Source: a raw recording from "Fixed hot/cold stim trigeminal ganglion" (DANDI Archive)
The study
The authors image larval zebrafish neurons by two-photon microscopy while flowing water is warmed and cooled in a fixed sequence. The target is the trigeminal ganglion, which holds the head's somatosensory neurons; the description also names the lateral hypothalamus.

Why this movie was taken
It is one of many recordings, several planes per fish, each with its own run; it was not chosen for what it shows and may be uneventful. Fish 48, 6 days old, nac -/-; Elavl3-H2B:GCaMP6s: neuronal nuclei brighten as calcium rises. The file name says 'vglut', possibly a second label. Single panel, one plane (index 0); neighbouring brain and ganglia may be in the field, and no structure is labelled. 198 frames, 0-1073 s, 5.4 s averaged a frame, so brief events are blurred; 0.434 µm pixels (field about 167 µm). Fixed contrast, no motion or bleaching correction; sideways or depth shifts can mimic activity. Water temperature: 24.6 °C at 0 s, 19.3 at 81 s, 25.2 at 116 s, 30.5 at 175 s, 29.2 at 198 s, 33.7 at 229 s, about 32 until 321 s, 19.3 at 416 s, 18.3 at 501 s, 24.8 at 547 s, 25.6 at 630 s, about 32 at 665-729 s, 25.7 at 811 s, 24.5 at 870 s, 18.9 at 927 s, 18.3 at 973 s, about 28 at 1011-1029 s, 25.9 at 1054 s, 30.9 at 1073 s.

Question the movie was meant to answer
Does nuclear calcium signal change with warming or cooling, in which cells and when, and can any change be told apart from tissue movement?

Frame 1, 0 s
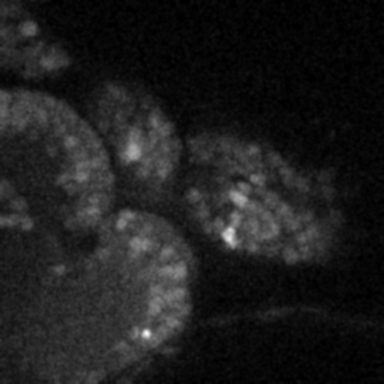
Trigeminal neurons sense heat, cold, touch and irritants: each sends one process into the head skin and another into the hindbrain. In zebrafish, TRPV1 opens in heat and its loss blunts behavioural heat responses, while TRPA1 channels are gated by both heat and cold in vitro (PMC8857925); the brain combines such input to guide swimming. Firing admits calcium, which reaches the nucleus, where histone-tethered GCaMP6s reports it slowly, over seconds. The water will be warmed and cooled repeatedly, so a true thermal cell should respond at matching phases in more than one cycle.

The plane cuts brain, where nuclei crowd the margins around dimmer, nucleus-poor areas that are probably neuropil, and two compact clusters of neurons beside it. The larger, more lateral cluster is probably the trigeminal ganglion; the smaller may be a neighbouring ganglion or another lobe, and no marker settles this.

At 24.6 °C, before the first cooling, most nuclei are dim. A few stand out: two groups within the lateral cluster, the brightest at its brain-facing edge, one cell in the smaller cluster, and a compact spot at the brain margin. These could be active neurons, but stronger reporter expression, or the possible second label, would look the same in one frame.

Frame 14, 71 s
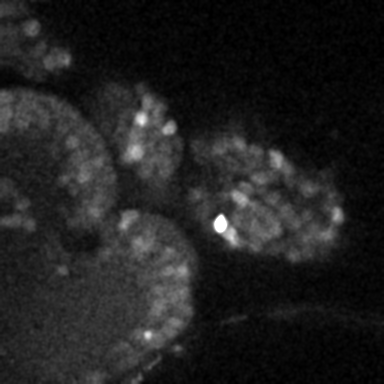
A sparse set of sensory neurons takes up calcium as the water cools from 24.6 °C toward 19.3 °C, making them candidate cold cells. At 60 s, a nucleus at the brain-facing edge of the presumed trigeminal cluster lights up within one frame beside the nucleus that was bright from the start, and by 71 s it is the brightest in the field. A far-edge neuron and some rim cells instead climb gradually from about 50-60 s. In the smaller cluster two cells brighten; by 71 s one has faded and an edge cell has joined. A gradual climb along the ramp fits cold drive better than an abrupt flash. Teleosts lack TRPM8, the main mammalian cold sensor (PMC8857925), so the channel responsible is open.

Movement is a poor explanation: neighbouring nuclei keep their arrangement, and most brain nuclei barely change. That selectivity also argues against cooling simply altering GCaMP brightness.

Earlier, at 5 s and still near 24.5 °C, a central group, an outer-third group and an isolated cell facing the smaller cluster fired together in the lateral cluster; they were dim by 16 s. Temperature had hardly changed, so touch, a struggle or scan onset is likelier. One cooling cannot prove temperature tuning.

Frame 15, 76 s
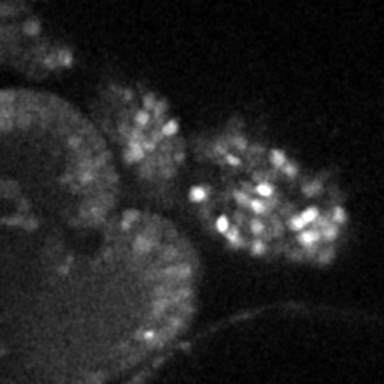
A synchronous volley now overlays the gradual cold recruitment in the presumed trigeminal cluster: within one frame, about ten previously dim nuclei brighten in the centre, in the outer third and at the isolated edge facing the smaller cluster. The central, outer-third and isolated-edge neurons also fired together at 5 s, near 24.5 °C, so they do not need cold to fire. The far-edge and rim neurons and the smaller cluster's edge cell, already climbing, brighten further, and the brain-facing cold candidate stays bright.

The water is near its 19.3 °C minimum and changes little over 5 s, so the abrupt, shared onset suggests a sudden common input rather than a cold threshold. A struggle, deforming the skin and firing touch neurons, is the leading explanation: the brain jumps by 0.8 µm in this frame, the largest jolt so far, and the thin line, probably skin, takes a different course. A depth shift could also have brought some bright nuclei into the plane, but the neighbouring brain brightens by only about 4% and its landmarks persist, so it probably does not explain everything. Decay and recurrence at the next cooling will help separate these.

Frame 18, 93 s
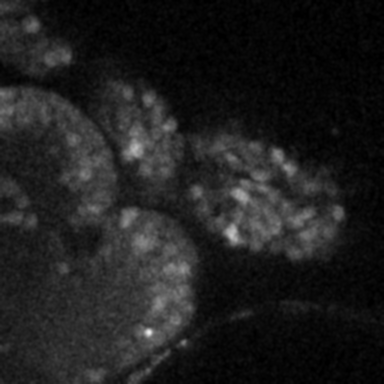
The sensory neurons clear their calcium as the cold phase ends: most cells of the shared burst stay bright at 82 s, fade by 87 s and are near their earlier dim level by 93 s, while the water warms from its 19.3 °C minimum. Such a fall over about 10 s fits slow decay of nuclear GCaMP6s after firing drops.

The cells do not share one time course. The first cold candidate is already much dimmer at 82 s, before appreciable rewarming, so it probably responds to cooling itself or adapts to cold. Two outer-rim neurons instead peak at 82 s. The smaller cluster's edge cell also fades, whereas the neighbour of the cold candidate stays bright, so its brightness may reflect expression or steady activity.

Several fading nuclei remain recognisable in place, which favours real calcium loss, though the slightly altered nuclear pattern at 93 s suggests a small depth shift contributes. A brief touch response would decay similarly, so cold tuning remains unproven.

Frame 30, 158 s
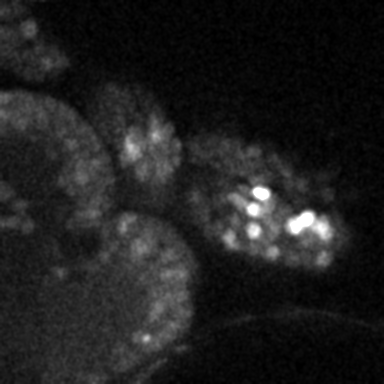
The central and outer-third neurons of the presumed trigeminal cluster fire another volley as the water warms through about 28 °C. They start loading calcium by 153 s and are intensely bright by 158 s, while rim cells and one cell in the smaller cluster rise more weakly. The same central and outer groups fired at 5 s near 24.5 °C and at 76 s near 19.7 °C, so a heat threshold alone cannot explain them. The brain jumps by 0.7 µm as this volley starts, so a struggle that fires touch or nociceptive neurons is probable, and warming may have provoked it. The ganglion shifts by only about 1.6 µm and the brain margin does not brighten, so movement in the plane hardly creates the change.

Earlier, two smaller-cluster neurons load calcium at 114 s, near 25 °C, and fade by 136 s. At 136 s, the brain-facing neuron that was the first cold candidate flashes again in the same place relative to its neighbours, when the water has only slipped from 25.2 to 24.4 °C, so pure cold tuning weakens. Its steady neighbour then brightens at 147 s, so my expression-or-steady-activity reading was incomplete: that cell also responds dynamically.

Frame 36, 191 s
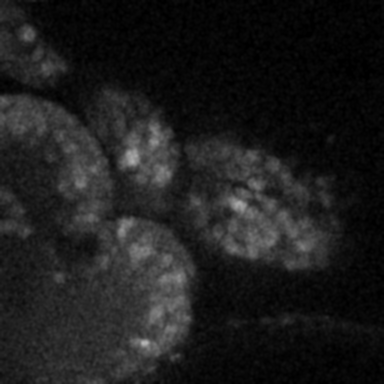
The sensory neurons of the presumed trigeminal cluster clear their calcium while the water is still warming toward 30.5 °C, so the volley did not track absolute warmth. By 163 s one central nucleus and the outer group remain recognisable but much dimmer, and by 169 s they are close to the surrounding level. Passing through intermediate brightness in place favours real calcium loss over cells leaving the plane. Firing probably stopped soon after it began, fitting a brief touch or struggle, or a rapidly adapting response.

One neuron in the smaller cluster behaves differently: it rises from 158 s, is bright from 163 s to about 180 s and fades by 191 s, spanning the temperature peak near 175 s. It is a better candidate for warmth, pending a repeat. A second smaller-cluster neuron, nearer the lateral cluster, begins to rise by 185 s.

In the lateral cluster, the brain-facing neuron that had been bright since the start sinks to background by about 180 s, while one elongated central nucleus stays moderately bright. The tissue drifts about 2 µm and the nuclear pattern changes, so depth could contribute to that loss and to other small late differences.

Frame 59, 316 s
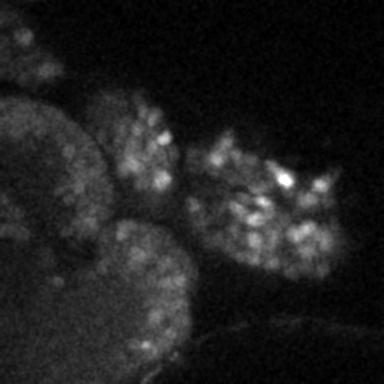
Heat-linked activity now separates into distinct modes. In the smaller cluster, the warmth candidate is dim at 196-202 s as the water dips toward 29.2 °C, bright again at 207-234 s as it climbs to 33.7 °C, and dim by 245 s although the water stays hot: a repeat that fits a rapidly adapting response to warming. A second smaller-cluster neuron, nearer the lateral cluster, climbs from 185 s and stays bright through 316 s, fitting sustained heat.

The central and outer-third groups of the presumed trigeminal cluster instead fire separate volleys at 212, 234 and 267 s and begin another at 316 s. The first three fade within about 10 s, while the water is at 32-33 °C. Temperature alone does not explain that cycling. The brain jolts at several onsets, by 0.7 µm at 234 s, so intermittent struggles, perhaps provoked by heat, probably do.

Rim neurons turn on from 229 s and recruit neighbours through 316 s, so they are heat candidates too.

The brain-facing neuron that was the first cold candidate flashes at 251 and 294 s, near 32 °C, so its cold reading fails. Nuclear texture changes leave some depth shift possible, but the neighbouring brain stays unbrightened.

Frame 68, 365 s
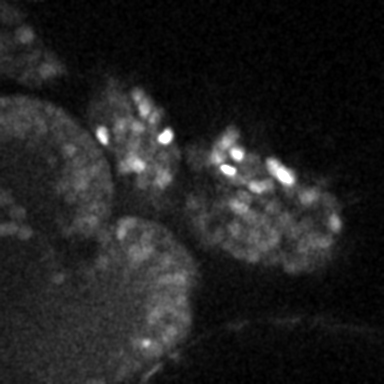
The sensory neurons trade one active set for another as the heat ends and the water cools from about 32 °C toward 26 °C (interpolated). The volley that began at 316 s peaks at 321 s and is nearly gone by 332 s; the central and outer-third groups of the presumed trigeminal cluster then stay dim through 365 s. That fits loss of heat, or of heat-provoked struggling, though their earlier pauses at steady heat keep this from being proof.

Cells nearer the rim take over in sequence: an adjoining upper central pair peaks at 338-349 s, the brain-facing neuron flashes at 343-349 s, and two neurons near the tip facing the smaller cluster and the elongated rim group are bright by 359-365 s. A far-edge neuron that climbed in the first cooling rises again from about 332 s, well above the cold minimum. In the smaller cluster, the edge cell that also rose then brightens strongly and a brain-side neuron turns on by 327 s, while the sustained-heat neuron starts to dim, as a heat cell should.

The rim cells remain bright or rebrighten in cooling, so their sustained-heat reading weakens. Rim nuclei change shape around 338-349 s, so depth shift may contribute, but the brain stays nearly constant.

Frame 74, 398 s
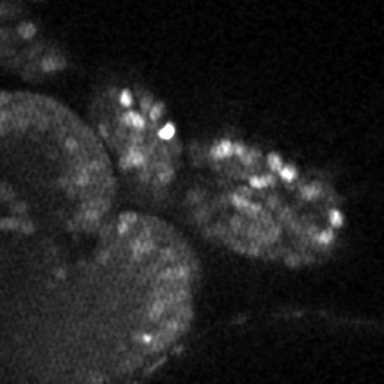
Sensory neurons turn over as the water cools from about 26 °C to 22 °C (interpolated), with no shared volley. In the presumed trigeminal cluster, the pair near the tip that was bright at 365 s clears most of its calcium by about 387-392 s, while cooling continues, which fits adaptation or a response to cooling rate (now about one and a half times faster than at first) better than a fixed cold threshold. One central cell flashes at 370 s, but the central and outer-third groups stay quiet.

The neurons that climbed in the first cooling are active again: a far-edge neuron, with a neighbour, nears its maximum by 398 s, the elongated rim pair stays bright and the smaller cluster's edge cell never falters. This second occurrence is the best support so far for cold drive. In the smaller cluster, the brain-side neuron fades at 387 s as one at the tip switches on.

Depth shift is a real rival in places: the lateral cluster's tip disappears between 376 and 381 s, just as a new edge nucleus appears, and nuclear patterns change in both clusters.

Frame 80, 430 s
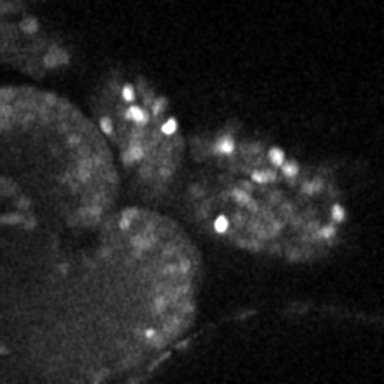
Cold now holds a slowly recruited set of sensory neurons near its peak while single cells join one at a time. As the water reaches 19.3 °C, the far-edge neuron peaks at about 414 s, with the rim pair and the smaller cluster's edge and tip cells still bright, much the set that climbed in the first cooling. Against this, a neuron of the presumed trigeminal cluster, at the edge nearest the smaller cluster, loads calcium abruptly between 409 and 414 s, then begins to fade by 430 s. The brain-facing neuron appears faintly at 419 s and is intensely bright by 425 s. A brain-side neuron of the smaller cluster turns on at 430 s.

The staggered onsets probably reflect separate thresholds or delays, though spontaneous firing remains possible. The field drifts about 2 µm, but neighbouring nuclei keep their arrangement across each onset, so movement is an unlikely cause.

No synchronous volley recurs at essentially the temperature of the 76 s volley, and the central and outer-third groups stay quiet. That weakens a shared cold threshold and favours a struggle. The brain-facing cell sits where the first cold candidate did, but it has also fired near 24 and 32 °C, so this bout is weak evidence for cold.

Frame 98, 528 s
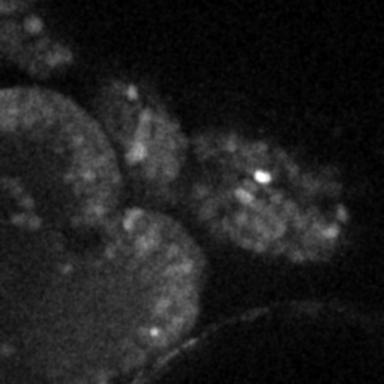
The cold plateau does not hold most sensory neurons active, so many earlier cold responders probably adapt or fire only in bouts. While the water stays near 18-19 °C, the far-edge neuron of the presumed trigeminal cluster loses most of its calcium by 452 s. The tissue then sits almost still for about a minute, so this decline is unlikely to be sideways movement. The brain-facing neuron has faded by 447 s, and so has the edge cell nearest the smaller cluster. One member of the rim pair instead intensifies by 463 s, stays bright to 496 s and dims by 512 s as rewarming starts. That timing suits sustained cold, but rim cells also fired in heat, so selectivity is doubtful.

In the smaller cluster, a neuron beside the persistent edge cell peaks at 479-485 s. The edge cell itself finally dims by 496 s, before rewarming, and is lost by 528 s. Its gradual fade favours falling calcium, though altered nuclear texture leaves some depth shift possible.

Early rewarming (about 19-20 °C) brings new activity by 507-512 s: the edge cell nearest the smaller cluster apparently flashes again, and an elongated central neuron switches on, remaining bright at 528 s. These may sense warming rate or cold offset, or be spontaneous.

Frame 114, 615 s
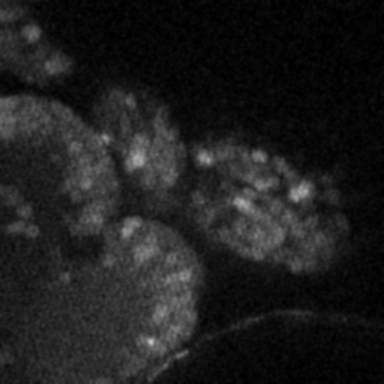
The sensory neurons keep firing in short, changing combinations even after the water settles near 25 °C, so much of this activity is not set by temperature alone. The central and far-edge neurons active at 528 s in the presumed trigeminal cluster have lost their calcium by 545 s, as rewarming ends. The brain-facing neuron, faint at 545 s, is intensely bright at 550-556 s, together with an upper central neuron, an outer-rim neuron and the smaller cluster's tip cell. The brain-facing and rim cells are dim by 572 s.

This could be a delayed response to rewarming, touch or spontaneous firing; for the brain-facing cell, which has already fired in cold and in heat, spontaneous bouts are the simplest. A different central neuron then peaks near 566-572 s, dims by 588 s and brightens again at 599 s, cycling at nearly constant temperature. That weakens thermal readings built on single coincidences.

At 610-615 s, three rim neurons brighten. The tissue has drifted about 3.7 µm since 528 s, but slowly, and by only 0.3 µm between 604 and 615 s, so a sudden depth change is an unlikely cause. The steady central nucleus and the brain also barely change through the 545-556 s rise.

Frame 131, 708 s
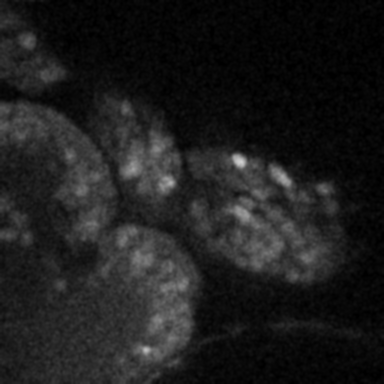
Heat again sets off a synchronous volley: at 654-659 s, as the water warms through 30-31 °C, the central and outer-third groups of the presumed trigeminal cluster load calcium together, in the arrangement seen at 158 and 212 s, and are nearly dim by 664 s. The brain jumps by 0.6 µm at the onset, so a heat-provoked struggle is again probable. Just before, a single upper central neuron is bright at 643-648 s.

The smaller cluster repeats its two warm patterns. The neuron that followed both earlier warmings brightens from 654 s, is clear until about 681 s and sinks back although the water holds near 32 °C, which fits a response to warming that adapts. The neuron nearer the lateral cluster rises steadily from 675 s through 708 s, as in the first heat, and now has a second cycle behind its sustained-heat reading. Both remain candidates: one could respond to heat indirectly, and the tissue drifts through the heating.

A rim neuron brightens by 692 s and is stronger at 708 s, joined by another rim cell and more weakly by one further out. The skin line and a brain-margin spot also change, so depth shift may hide or reveal some cells, although the brain does not brighten in the volley.

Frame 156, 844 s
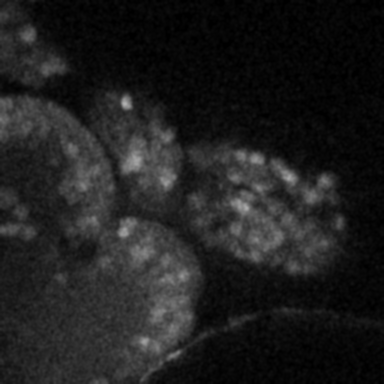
Cooling out of the heat recruits sensory neurons in sequence, peaking near 26-27 °C. In the presumed trigeminal cluster, the rim neurons bright at 708 s are dim by 730 s, while the water is still near 32 °C, again weakening their sustained-heat reading. An elongated rim neuron is bright by 746-752 s, upper rim and upper central cells join by 773 s, and at 801 s the brain-facing neuron, only moderate at 752 s and dim at 773 s, becomes intense. It is dim by 822 s, when a cell at the outer corner of the rim flares. Most are weak by 844 s, as cooling slows.

Rim then brain-facing recruitment resembles 338-365 s, favouring heat offset or cooling rate. But the brain-facing cell also fired at 556 s after rewarming, so bouts unrelated to cooling remain possible. The smaller cluster's tip cell is bright at 730 s, before cooling, dim at 752 s, then strong at 801-822 s. Its sustained-heat neuron peaks near 746 s and declines as the water cools, completing a second cycle.

Tissue drifts about 3 µm and the skin line changes, so weak rim differences may reflect depth; the brain-facing flash beside a steady central nucleus probably does not.

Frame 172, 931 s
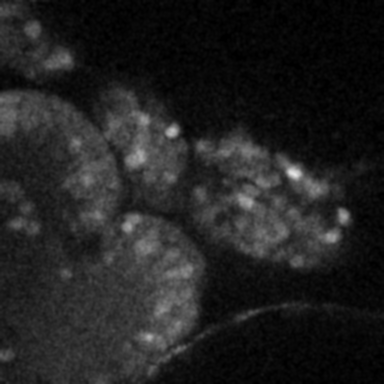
Cooling again recruits sensory neurons in sequence, and the far-edge and rim neurons do so for a third time. In the presumed trigeminal cluster, the far-edge neuron climbs from about 893 s and peaks with a neighbour at 915 s, near 20 °C, and the elongated rim neuron is bright from about 880 s to 931 s. The smaller cluster's edge cell joins from 920 s. These cells rose together in the first cooling and again by 398-430 s, and the far-edge cell was dim through both heats, so cold or cooling drive is now well supported for it; the rim cells have also fired in heat.

Other neurons fit less well. An upper central neuron starts loading calcium by 861 s and is intense at 871 s, near 24.5 °C, before the steep cooling; its neighbour joins by 877-888 s, along with two tip cells of the smaller cluster, and the pair has gone by 915 s while cooling continues. The brain-facing neuron has another bout at 893-904 s.

The synchronous central and outer-third volley is again absent near 19 °C. Drift of about 3 µm and changed tip texture may exaggerate the tip cells' loss, but the central pair flashes beside a steady nucleus.

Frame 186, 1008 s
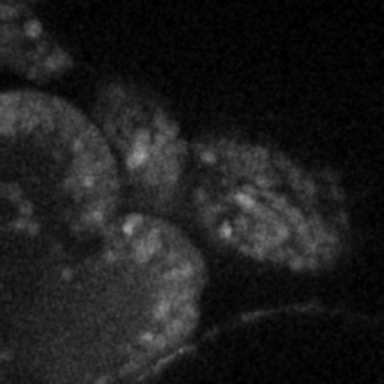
Cold recruitment peaks, then adapts. At 937-948 s, near 18.7 °C (interpolated), an upper central row, the elongated rim group, the far-edge neurons and an outer-corner rim cell of the presumed trigeminal cluster are bright together, with the smaller cluster's edge cell. This is not the volley of 76 s: the set builds over several frames rather than one, the tissue does not jolt, and the central and outer-third groups stay silent. The far-edge, rim and edge cells among them climbed in both earlier coolings, so cold is the simplest drive for those, with some neurons delayed until the water has settled.

By 959 s the upper central row has dimmed, while one neuron near the tip becomes intense. Most activity has faded by 970-980 s, before substantial rewarming, which suggests adaptation or brief bouts. Rewarming leaves the cluster quiet at 997 s; by 1008 s (about 27 °C) only a brain-facing neuron and, weakly, a tip neuron brighten.

The tip's changing outline implies some depth shift, but the brain and central nucleus stay nearly steady.

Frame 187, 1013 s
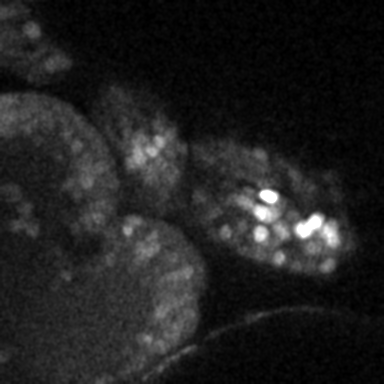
The central and outer-third neurons of the presumed trigeminal cluster fire together once more as rewarming reaches about 28 °C. Within one frame, three central nuclei and a tight outer-third group become bright, some saturated, with weaker rises along the rim. The arrangement and temperature resemble the 158 s volley, and the second heating evoked the same volley at 654 s, so rewarming or heat has preceded it in all three cycles. Yet the same cells also fired at 5 s near 24.5 °C and at 76 s in the cold, so heat is not required. The brain jumps by 0.6 µm in this frame, as at most earlier volleys: either a struggle fires these neurons through the skin, or heat drives them and they help trigger the struggle.

Two smaller-cluster neurons rise modestly, while the brain-facing neuron bright at 1008 s fades in place.

The skin line shifts and nuclei look sharper and rounder, so a depth change probably contributes. It hardly explains the whole rise, since the brain brightens by only about 2% and the elongated central nucleus stays similar.

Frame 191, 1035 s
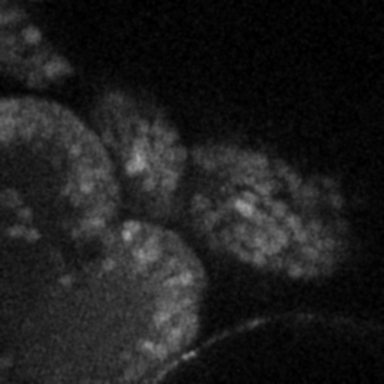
The sensory neurons of the presumed trigeminal cluster shut down almost as fast as they fired, although the water holds near 28 °C until 1029 s, so the burst did not report steady warmth. At 1019 s the upper central neuron and the outer-third group are still recognisable but far dimmer, and by 1024 s they match their neighbours. That stepwise fading in place fits calcium clearing after a brief volley, much like the end of the 158 s burst: a rapidly adapting response to warming, or a brief touch or struggle.

Several lower central and rim nuclei instead vanish within one frame, quick for nuclear GCaMP6s, as the sharp, round nuclear pattern of 1013 s gives way to a blurrier one. Some cells therefore probably left the plane, and a passing movement during the burst makes a struggle more plausible.

Two smaller-cluster neurons also fade by 1019 s. The elongated central nucleus and brain persist, and no new burst accompanies cooling by 1035 s.

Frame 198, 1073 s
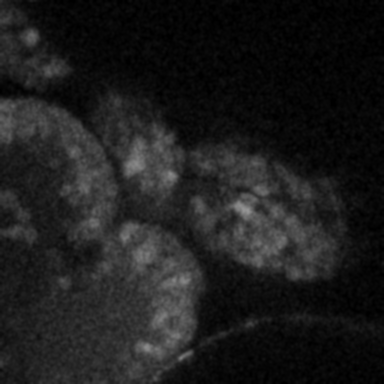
A short sequence of single sensory neurons follows the volley as the water cools from about 28 °C. In the presumed trigeminal cluster, the brain-facing neuron loads calcium at 1040 s and peaks at 1046 s, when an upper central neuron and the smaller cluster's tip cell join it. The brain-facing and tip cells also fired together at 556 and 801 s, all near 25-27 °C, but the upper central partner at 556 s was a different cell. The brain-facing neuron has now fired about a dozen bouts between 19 and 32 °C, so recurring spontaneous activity explains it more simply than mild cooling.

One brain neuron between the two lobes is faint at 1051 s, bright by 1057 s and fades by 1068 s: a lone flash, not evidence of thermal processing. The ganglion's edge cell nearest the smaller cluster is active at 1062-1068 s.

By 1073 s (30.9 °C) most are quiet, and neither the central and outer groups nor the smaller cluster's warming neuron responds on passing 29 °C. Adaptation could explain that; a fixed heat threshold alone cannot. Steady neighbouring nuclei argue against movement for the main flashes, though slight drift clouds the last, weak changes.

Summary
Trigeminal neurons carry heat, cold, touch and irritant signals from the head skin into the hindbrain. Firing admits calcium, which nuclear GCaMP6s reports over seconds. Here sensory neurons in two clusters, probably the trigeminal ganglion and a neighbouring ganglion or lobe, show several kinds of activity while most of the brain stays nearly steady. A central and outer group fires nine synchronous volleys, at 5, 76, 158, 212, 234, 267, 316-321, 654-659 and 1013 s, each fading within about 10-15 s and most accompanied by a jolt of the tissue. Far-edge and rim neurons and the smaller cluster's edge cell instead climb in all three coolings (about 60-93, 332-517 and 880-970 s), the far-edge cell fading before the long cold ends. In the smaller cluster, one neuron brightens briefly during warming (158-191, 207-234, 654-686 s), and its neighbour through both heats (185-376 and 675-828 s). Other cells, such as the brain-facing neuron, fire in bouts at almost any temperature.

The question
Yes for a few cells, with reservations. The far-edge neuron is the best cold or cooling candidate: bright in three coolings, dim in both heats. The smaller cluster's edge cell is similar but also fired at 289-310 s in heat. The two smaller-cluster warm neurons are the best heat candidates, one for warming and one for sustained heat, over two heat phases. The volleys are not temperature-specific: seven of nine fall at about 28-33 °C, but the others came at 24.5 and 19.7 °C, and a struggle probably accompanies most. Movement tracks temperature: tissue slides about 4-8 µm between cold and hot phases and the nuclear pattern changes with it. Yet the far-edge neuron falls at 93-103 s and 430-452 s while displacement stays near its maximum, so movement does not explain it. The sustained-heat neuron follows displacement almost as well as temperature, so depth is not excluded there. Other recordings of this protocol, one from this fish and two from others, also contain cells bright in all three cold phases.

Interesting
First, the volleys may be nociceptor firing tied to struggles that heat makes likelier. In mouse trigeminal ganglion, heat and noxious mechanical stimuli broadly activate nociceptor classes (PMC12222022), so one population could serve both. Confidence is moderate that struggles accompany the volleys, low on which comes first; record tail movement, then paralyse the fish and repeat the heating.

Second, two neighbouring smaller-cluster neurons seem to split warmth into rate and level: one adapts within tens of seconds at steady heat, the other lags and persists. The first stayed silent when the water again passed 29 °C at the end, so recent history may matter. Confidence is moderate for the first and low for the second; use steps and ramps of different rates with depth correction.

Third, the brain-facing neuron fired about a dozen bouts between 19 and 32 °C, having looked like a cold cell at first. It may be spontaneously active or driven by touch. Confidence is moderate that it is not thermal; record it for long periods at constant temperature and map its receptive field.

